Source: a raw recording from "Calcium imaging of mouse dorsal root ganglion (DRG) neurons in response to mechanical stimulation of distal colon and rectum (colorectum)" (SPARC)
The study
The authors keep mouse colorectum, spinal nerves and T12 to S1 DRGs connected ex vivo in warm Krebs solution, stimulate the colorectum mechanically (distension, mucosal shear) and then chemically, and image the sensory neurons to characterise which respond and where they lie.

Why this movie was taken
It is one of many routine recordings, not chosen for what it shows, and may be uneventful. It shows the T12 DRG of a male mouse (20200515, 23.8 weeks, saline group). The stimulus, read from the file name, is fluid flow along the colorectal lining; onset times are not recorded. VGLUT2 sensory neurons express GCaMP6f (brighter when calcium rises); widefield. Only a small share of a ganglion's neurons serve the colon. Top: fluorescence as deposited, reduced in size. Bottom: same field, aligned, each spot's rise over baseline relative to its surroundings (black none, white 4%), lightly smoothed; it hides field-wide changes, and movement, focus shifts or debris can light it up. Rings or crescents when tissue shifts are probably dust on the optics. 175 frames, 0 to 34.8 s, one kept in 12 of 2100, so brief events can be missed. Scale unknown; the record's pixel size and frame rate don't fit this file.

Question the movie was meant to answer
Do any neurons in this ganglion change their calcium signal during mucosal shear, and if so where and when?

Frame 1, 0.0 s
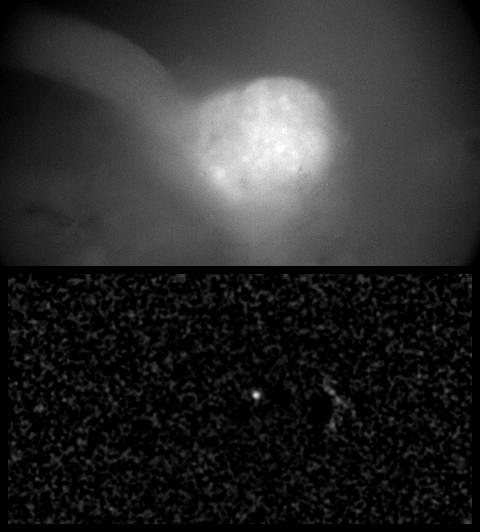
The T12 ganglion holds the cell bodies of sensory neurons whose single axon splits, one branch running to peripheral tissue and the other to the spinal cord. Here it is a compact, bright mass joined to a dimmer nerve trunk, either spinal nerve or root, because VGLUT2 somata packed with GCaMP6f outshine the thin axons. The few neurons that serve the colon normally detect stretch or stroking at endings in its wall. Mechanically gated channels depolarise the ending, spikes travel to the ganglion and invade the soma, and voltage-gated calcium channels open there, so GCaMP6f brightens quickly and fades over a second or so as calcium is cleared. Flow along the lining asks which somata are driven by shear.

At the start nearly all the ganglion is quiet relative to its baseline, although steady differences in brightness between somata probably reflect expression and depth. One compact, soma-sized spot in the middle of the ganglion is already raised, consistent with a single neuron having elevated calcium. With stimulus onset unknown, this could be spontaneous firing or a response already under way; its time course must decide. The faint crescent on the ganglion's margin opposite the trunk is more likely tissue shift than neurons firing.

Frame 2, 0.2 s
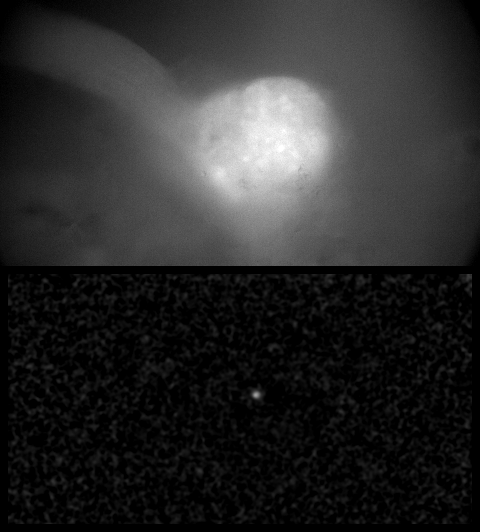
The single neuron in the middle of the ganglion still has raised calcium, though its signal is a little weaker than at the start, and no other soma has joined it. A modest drop over 0.2 s fits a cell whose calcium entry has slowed or stopped. Pumps and exchangers would then be clearing calcium while GCaMP6f releases it over several hundred milliseconds. Two time points cannot separate that from flicker or from firing that continues at a lower rate.

The crescent on the far margin has vanished within the same interval, which supports the earlier reading of a brief tissue shift. The spot keeps its place and compact shape as the crescent goes, so that shift is unlikely to explain it, and a real somatic calcium signal becomes more probable. Whether mucosal shear drives this cell is still open, since its rise came before or at the first frame.

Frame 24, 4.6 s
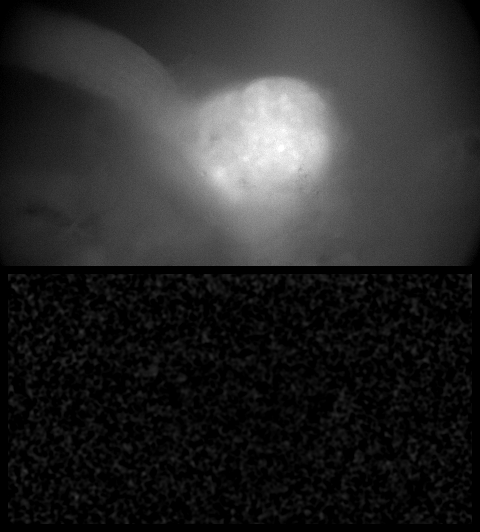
The single active neuron in the middle of the ganglion fires repeatedly for about four seconds and then returns close to baseline. Its calcium does not simply wax and wane: it jumps within one 0.2 s step at 0.8, 2.4 and 3.2 s, and after each jump sinks again over roughly 0.6 to 1.4 s. That sawtooth is what separate spikes or very short volleys produce, each opening somatic calcium channels abruptly, with GCaMP6f fading before the next arrives. The fall over the first 0.6 s fits the same pattern, so the dip at 0.2 s was probably real clearance after an earlier volley. In this kind of preparation GCaMP6f resolved individual evoked spikes up to about 4 Hz (PMC6513768), so a low, irregular rate fits better than a dense train. After 3.2 s no new jump comes and the signal sinks into the background by about 4.6 s.

A faint patch at the ganglion's far margin comes and goes, probably tissue movement, and the neuron's signal does not follow it. No other soma has clearly joined, so this is one cell's activity, either spontaneous or the end of a shear response.

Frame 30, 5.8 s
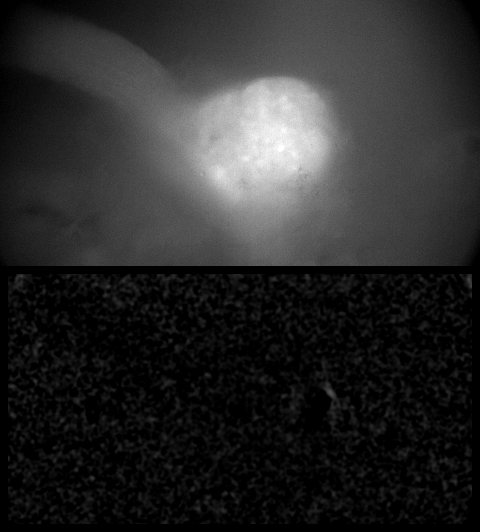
The first neuron stays essentially at baseline after its long episode, with only a trace of residual calcium until about 5 s, which supports the view that its firing really stopped. A few isolated spikes could still be too small to see.

A different soma, about two and a half cell-widths away on the side of the smooth outer border, begins to rise very slightly. From about 4.6 s its fluorescence sits roughly half a percent above its earlier level, too weak to stand out as a spot but steadier than comparable places in the ganglion. Sparse spikes could do this, each adding a little calcium to the soma.

The most visible change is at the far margin, where a faint patch appears by 4.8 s, weakens around 5.2 s and sharpens into a thin streak by 5.6 to 5.8 s. An active cell body should fill a rounded area and then fade. This signal follows the edge, with a dark zone just inside it, as expected when the bright ganglion shifts slightly against its dim surroundings. No shear-driven neuron can be identified in this interval.

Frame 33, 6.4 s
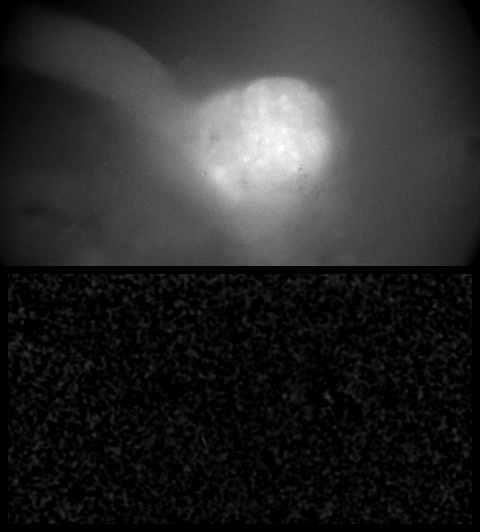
The attached tissue starts to move in earnest, while the neurons stay nearly quiet. From 5.8 to 6.2 s the nerve trunk is displaced several times farther than in the preceding seconds, and the haze around the ganglion begins to flicker with it, so the whole preparation is being pushed. Fluid starting to flow through the attached colon, or the pump that drives it, would do this, which makes about 5.8 s a candidate onset for shear. That is a guess, because nothing in the record marks the flow.

The streak along the ganglion's far edge and a second, roughly parallel one just outside the mass of cell bodies at 6.0 to 6.2 s change together with this movement, so they are displacement and not calcium entering a soma. The dark zone inside the edge fills in by 6.4 s, but the trunk does not come to rest.

The first neuron remains at baseline. The second soma stays very slightly raised, about as before the movement began, so no response to the new movement is visible yet.

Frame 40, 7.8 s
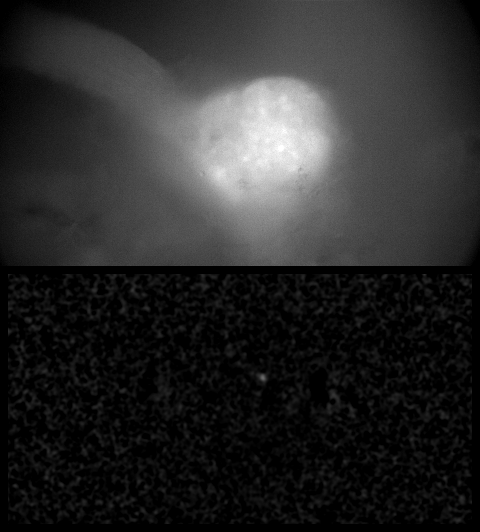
A second neuron now fires clearly. It is not the cell that was active at the start: its soma lies about two and a half cell-widths away, toward the smooth outer border, while the first neuron stays at baseline. This is the cell whose calcium had been very slightly raised since about 4.6 s. It becomes faintly visible by 7.2 to 7.4 s and climbs through 7.6 and 7.8 s. GCaMP6f reports an isolated spike within about 0.1 s, so a climb lasting at least 0.4 s suggests a train of spikes, each adding calcium faster than the soma clears it.

The trunk and the far margin keep moving throughout, with a dark zone inside the edge at 6.6 to 6.8 s and again at 7.6 to 7.8 s. The neuron's signal climbs steadily through these to-and-fro shifts and holds its place, so movement is unlikely to explain it. The clear rise comes some 1.5 s after the strong movement began. If that movement marks flow, a shear response is possible, but the faint rise preceded it, so spontaneous firing that gathers pace is equally possible.

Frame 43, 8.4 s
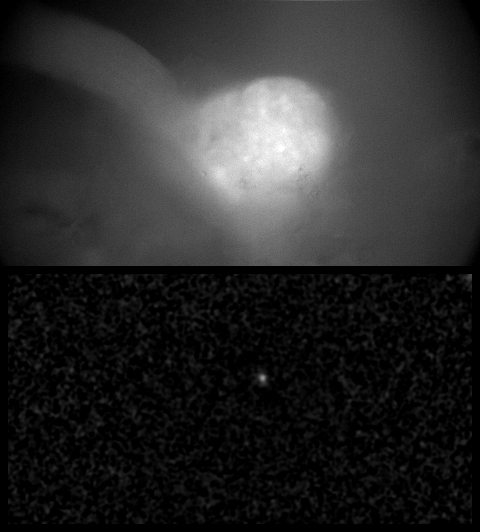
The second neuron is still firing, because its calcium keeps building instead of fading. The GCaMP6f signal strengthens through 8.0 s and is brighter and rounder by 8.2 to 8.4 s, a full second after it first stood out. A single short burst would probably be past its peak by now, so spikes are likely still arriving and opening somatic calcium channels faster than pumps and exchangers clear the load. The rounder shape fits calcium spread through a whole cell body.

The trunk continues to swing and the surrounding haze to flicker, so the tissue has not steadied. The neuron's smooth climb does not follow those rapid reversals, which argues against movement as its cause. No other soma joins, so if shear is driving this cell, it is not visibly recruiting others in this ganglion. Spontaneous firing remains possible.

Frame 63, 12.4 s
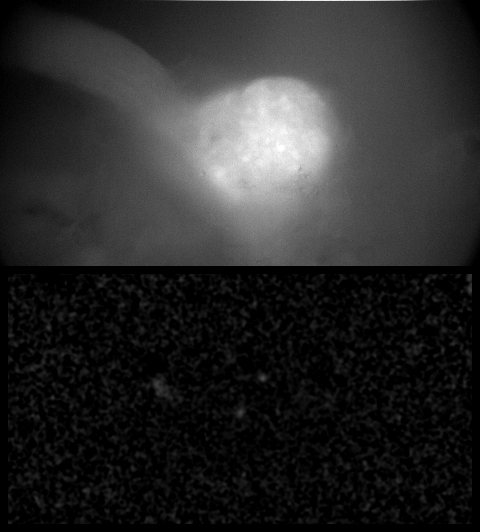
The second neuron stays active for most of this interval, then winds down slowly. Its calcium is highest near 8.6 s, still clearly raised through about 11.0 s and roughly half its peak at 12.4 s, so this episode has already lasted 5 s. A fall this gradual is slower than GCaMP6f's own decay, so the firing rate is probably declining, perhaps as the ending adapts or its drive wanes.

A third neuron is joining. A compact, soma-sized signal slightly toward the trunk is just detectable by about 9.6 to 10.0 s, and clearer at 11.8 and 12.4 s. Its slow build-up over more than 2 s suggests sparse spikes accumulating calcium, but it is still weak.

Over the same period a broader, ragged patch in the nerve trunk near the ganglion flashes on and off about once a second, with a dark zone beside it. That is the trunk swinging to and fro, not a soma firing. The third cell's slow climb does not follow that rhythm, although movement could add to its flicker. Shear remains unproven as the cause.

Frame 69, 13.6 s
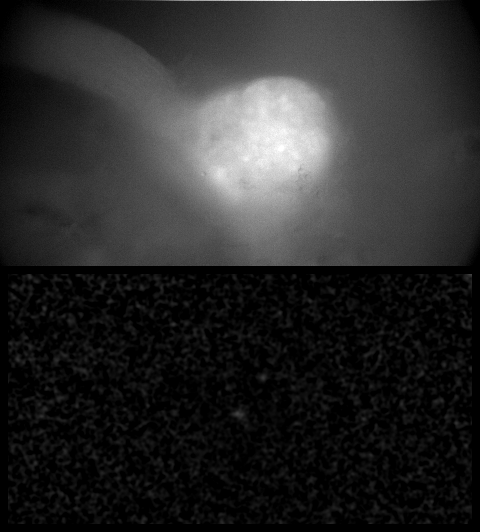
The third neuron now looks real: the compact signal slightly toward the trunk holds its place throughout and is a little broader at 13.6 s. Raised for about 4 s, far longer than GCaMP6f takes to fade after a brief burst, it suggests repeated spikes still reloading the soma with calcium. The second neuron, by contrast, keeps winding down. At 13.6 s it is faint but still at more than a third of its peak, so its firing has probably slowed further and not yet stopped.

The trunk patch fades by 12.8 s, returns at 13.2 to 13.4 s with a dark zone beside it, and is gone again by 13.6 s. The third neuron's signal does not follow it, which weakens the worry that trunk movement produced that spot.

One cell rising as the other falls suggests separate drives or different adaptation rather than a shared burst, but neither can be tied to shear without the flow timing.

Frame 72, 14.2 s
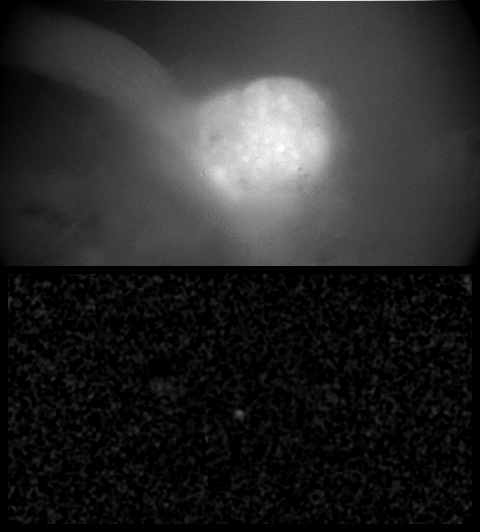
The third neuron is now the most active cell, and it is probably still firing. Its calcium stays raised at every time point and looks slightly brighter and more compact by 14.2 s, over 4 s after it first became detectable. GCaMP6f from one brief burst should have faded long before, so spikes are probably still reopening calcium channels in the soma. The brightening itself is close to the noise and need not mean faster firing.

The second neuron is nearly back at baseline by 14.0 to 14.2 s, so its long episode is ending, perhaps with a few last spikes.

The trunk patch returns at 14.0 s with a dark zone beside it, as expected while the trunk keeps swinging. The third neuron was already raised at 13.8 s without it, so its signal again looks independent of movement. Its outlasting the second cell fits separate drives or adaptation rates, but does not show that either responds to shear.

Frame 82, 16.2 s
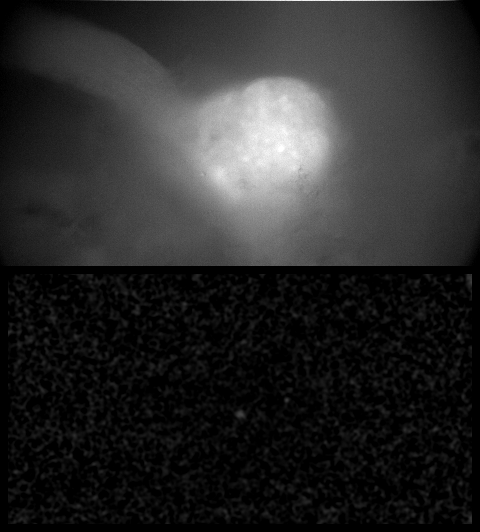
A fourth neuron fires beside the ongoing activity. Its compact, small soma lies on the side of the third neuron away from the trunk, at a place where neither the first nor the second cell sits. Its calcium is first detectable at 14.6 s, clear at 15.2 to 15.6 s, weaker at 15.8 s and under half its peak by 16.0 to 16.2 s. Rising and falling within about 1.5 s fits one short volley of spikes, after which pumps and exchangers clear the calcium and GCaMP6f dims at close to its own rate. The remaining signal could be late spikes or slower clearance.

The third neuron stays raised throughout, though perhaps slightly dimmer by 16.2 s. Over 6 s of elevated calcium still favours repeated firing, so the two cells are behaving differently: one sustained, the other brief.

The trunk patch flickers at 14.8 and 15.8 s but is absent at 15.2 and 15.6 s, when the brief signal is strongest, so movement is an unlikely cause. Neither pattern can be assigned to shear without the flow timing.

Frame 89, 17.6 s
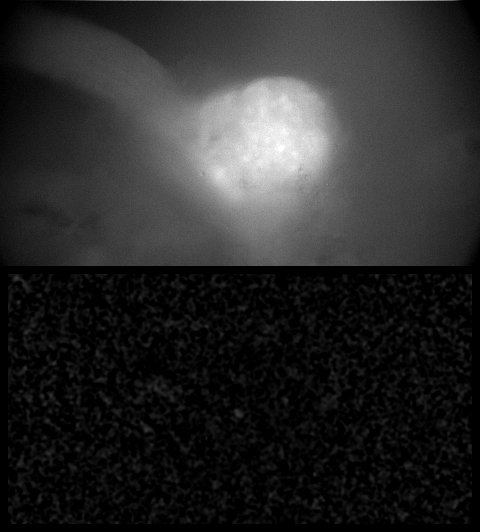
The third neuron is still active: its calcium holds through 16.8 s and is slightly dimmer from 17.2 to 17.6 s. About 8 s after it first became detectable, spikes are probably still reaching the soma, because GCaMP6f would lose most of its signal within about a second of the last one. The drop is small, and could be sparser firing through adaptation or weakening drive, or only noise.

The fourth neuron, on the side away from the trunk, is not finished. Its calcium recovers to about half its first peak at 16.4 to 17.0 s, then sinks again to a weak signal by 17.4 to 17.6 s. Clearance alone cannot make calcium rise again, so a second, smaller group of spikes probably reloaded the soma.

The trunk patch returns at 16.6 and 17.6 s as the trunk keeps swinging, but the third neuron is bright at one time and dim at the other, so tissue movement does not explain its course. No new soma joins, and shear remains unproven as the cause.

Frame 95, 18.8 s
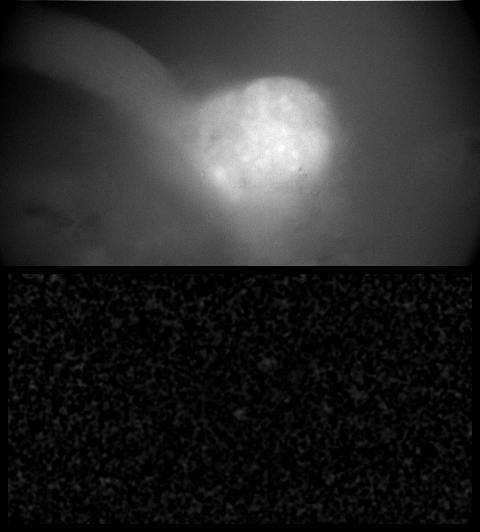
The third neuron has not stopped firing: its calcium is clear again at 18.0 to 18.2 s, then weakens and is dim and diffuse by 18.8 s. The slight decline at 17.2 to 17.6 s was therefore at most a lull. About 9 s after it first became detectable, uneven spiking probably still reloads the soma between partial clearances, though these swings are only modestly above noise and the moving tissue could add to the quickest of them.

A small signal also strengthens on the side away from the trunk at 18.0 to 18.2 s and fades by 18.6 to 18.8 s. It lies exactly on the fourth neuron, so a few more spikes there are the likely cause, as a third and weaker rise after its burst near 15.4 s.

The trunk patch returns at 18.4 to 18.6 s, after the third neuron's recovery. A faint, broad patch near the smooth outer border by 18.8 s is not yet a convincing soma. Shear remains unproven as the drive.

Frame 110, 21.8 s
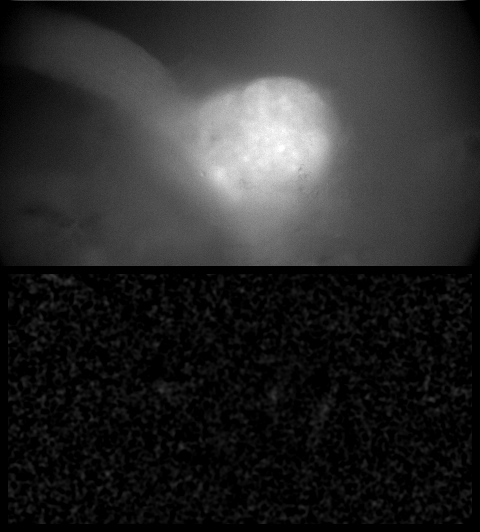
A fifth neuron fires a short episode, after which the ganglion is nearly silent. This cell lies near the smooth outer border, away from the trunk junction and about two cell-widths from the second neuron. Its signal is diffuse at 18.8 s, compact by 19.2 s and clearest at 19.6 to 19.8 s. It halves by 20.4 s, lingers or recovers slightly at 20.6 to 20.8 s, and is gone by about 21.4 s, so a few late spikes probably stretched the clearance of its calcium. A patch in the trunk is present at 19.2 s but gone at 19.8 s, when this soma is clearest, so movement is an unlikely cause.

The third neuron dips near 19.6 to 19.8 s, is weakly raised again around 20.4 s and fades by about 21.2 s, which ends an episode of more than 11 s.

At 21.8 s, a streak along the far margin and a renewed trunk patch show that the tissue is still moving. A faint, broad mark in the middle of the ganglion appears with them and cannot yet be called a neuron. The quiet could follow waning drive or the end of spontaneous bursts; shear remains unproven.

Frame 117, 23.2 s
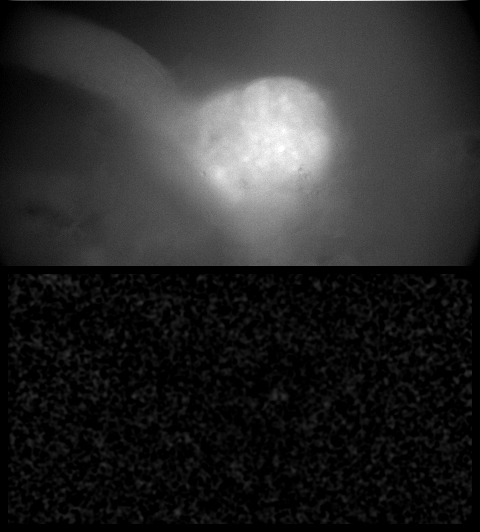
The fourth neuron fires briefly and weakly. A small, sharp spot at its site rises at 22.0 s, is strongest at 22.2 s and sinks away by about 23.2 s. An abrupt rise and a fade of about a second fit one or a few spikes, with pumps and exchangers then clearing the calcium at near GCaMP6f's own rate. The far-margin streak is gone by 22.2 s and the trunk patch is absent at 22.2 and 22.4 s, while this spot is at its clearest, so tissue movement is an unlikely cause.

The mark that appeared beside it at 21.8 s behaves differently. It is broader than a soma, ragged, and stays at a low, nearly steady level with no clear rise and fall, so a slow change in focus or background is at least as likely as a second cell firing. It is not the first neuron, whose own site stays at baseline.

A second faint spot near the ganglion's edge, on the side bordering the dim tissue below the cell bodies, shows from 22.4 to 23.0 s and is lost by 23.2 s. The trunk patch returns during part of that time, so this spot could be displacement and is not yet a convincing neuron. Nothing links this renewed activity to shear.

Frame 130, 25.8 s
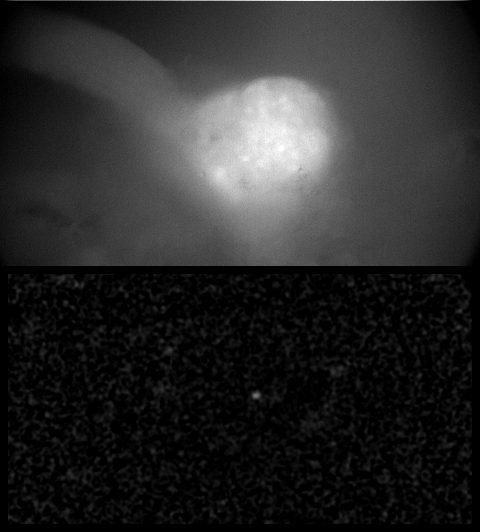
The first neuron begins to fire again. Its soma, slightly toward the trunk from the ill-defined central patch, is in exactly the place that was active when the recording opened, and it has been quiet for about 20 s. Its calcium is absent at 25.0 s, just detectable at 25.2 to 25.4 s, and by 25.8 s it is the brightest spot in the ganglion, small and round as expected of one soma. A climb over some 0.6 s suggests several spikes, each opening somatic calcium channels before the previous load is cleared. That differs from its opening episode, when calcium jumped and sank between spaced spikes.

The central patch stays low and broad, without a pulse that would mark it as a firing cell.

An elongated patch near the far margin from 23.6 to 24.4 s is probably tissue shift. It partly returns with a dark zone at 25.8 s, but the soma was already emerging at 25.4 s without it. Shear remains unproven as the drive.

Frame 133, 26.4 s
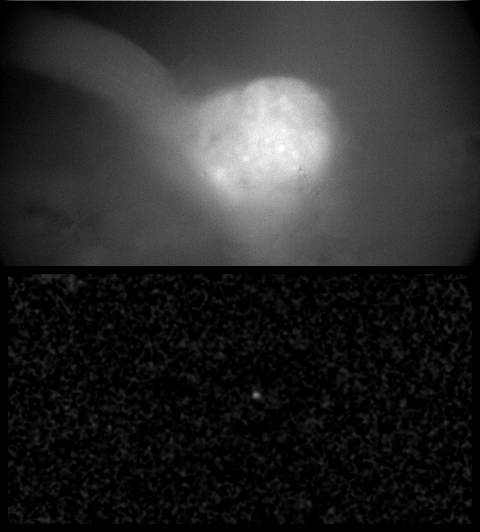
The first neuron's burst reaches its peak and starts to subside. Its signal stays compact and in place, is strongest at 26.0 to 26.2 s, about a second after it was first detectable, and is already weaker at 26.4 s. Calcium therefore built up while spikes kept opening somatic channels faster than pumps and exchangers cleared the load, and the balance has now tipped as firing slows or stops. There is no long plateau.

The far-margin patch and its dark zone linger at 26.0 s, weaken at 26.2 s and are gone by 26.4 s, while the soma stays clearly visible and in place. That makes it unlikely that tissue movement was adding to this spot.

No other soma clearly joins. One cell firing alone fits spontaneous activity as well as a sparse response to shear.

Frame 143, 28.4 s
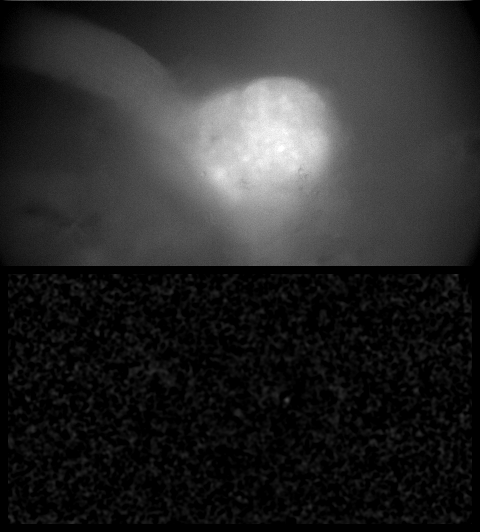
The first neuron stops firing, and its soma clears the calcium load. Its signal is clearly weaker by 26.8 s, faint at 27.0 s and nearly lost by 27.4 s. That loss, within about a second, is close to GCaMP6f's own decay after the last spikes as pumps and exchangers remove calcium. The burst therefore lasted roughly 2 s from rise to fall, unlike the slow wind-down of the second neuron's long episode.

The third neuron is weakly raised again from about 26.6 s, most visibly near 27.4 s, which a few spikes could produce. The fainter mark beside the first neuron at 26.8 to 27.0 s is the broad central patch, and it still does not pulse like a soma.

Between about 27.6 and 28.2 s the strong swinging of the trunk and the flicker of the surrounding haze die away, after some 22 s. If they marked flow through the colon, the flow has probably just stopped, about a second after this burst ended.

At 28.4 s a small spot appears exactly at the fourth neuron's site, weak but above noise, so that cell may be starting another burst.

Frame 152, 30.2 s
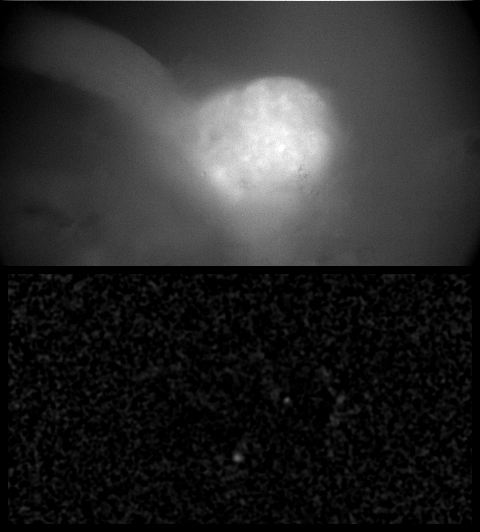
The fourth neuron fires a strong burst, of which the speck at 28.4 s was the beginning. Its calcium climbs sharply by 28.8 s, peaks near 29.0 s and then sinks gradually, to about half by 30.2 s. The fast rise fits a volley of spikes opening somatic calcium channels. The fall is slower than GCaMP6f's own decay, so sparser spikes probably continued behind the volley. The far-margin patch is gone at 29.2 s, when this spot is still bright, so movement is an unlikely cause. The burst began just as the strong movement of the tissue ended, so an after-effect of flow is conceivable, but this cell also fired while the tissue was swinging.

A sixth neuron starts as the fourth declines. A compact signal, absent at 29.6 s, appears by 29.8 to 30.0 s and is stronger at 30.2 s, at the ganglion's edge beside the dim tissue below the cell bodies. The doubtful spot on this side at 22.4 to 23.0 s lay nearer the margin, so it was not this cell. The far margin is shifting slightly again at 30.0 to 30.2 s, so this rise needs confirmation. Neither signal can be tied to shear.

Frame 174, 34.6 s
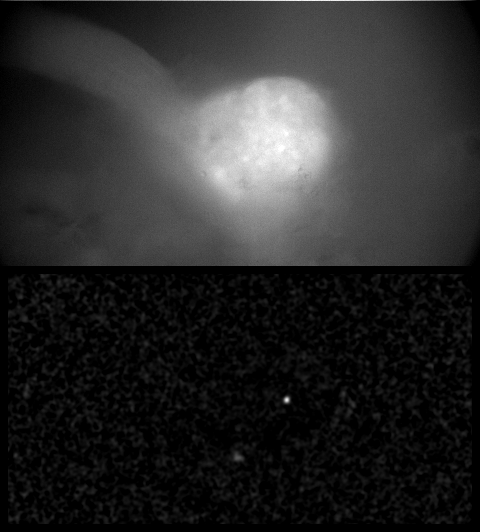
The sixth neuron, at the ganglion's edge beside the dim tissue below the cell bodies, is confirmed as active and then begins to wind down. Its calcium peaks at 31.0 s, stays high through 33.2 s, and falls to about half its peak by 34.6 s. More than 4 s of raised signal suggests repeated spikes reloading the soma until firing slowed. It stays bright at 31.6 s, when the far-margin patch has nearly gone, so the movement I worried about is an unlikely cause.

The fourth neuron fires again as this one declines. Its previous burst is almost cleared by 31.6 to 32.0 s; then the same spot returns faintly from about 32.6 s, steps up at 33.6 s, is clear at 33.8 s and brighter still at 34.6 s. This climb over 2 s suggests a spike train still adding calcium.

Separately placed cells therefore keep firing in staggered bursts, even though the tissue has been comparatively still since about 28 s. That fits independent spontaneous activity or sparse, unsynchronised colonic drive; without flow timing, shear remains unproven.

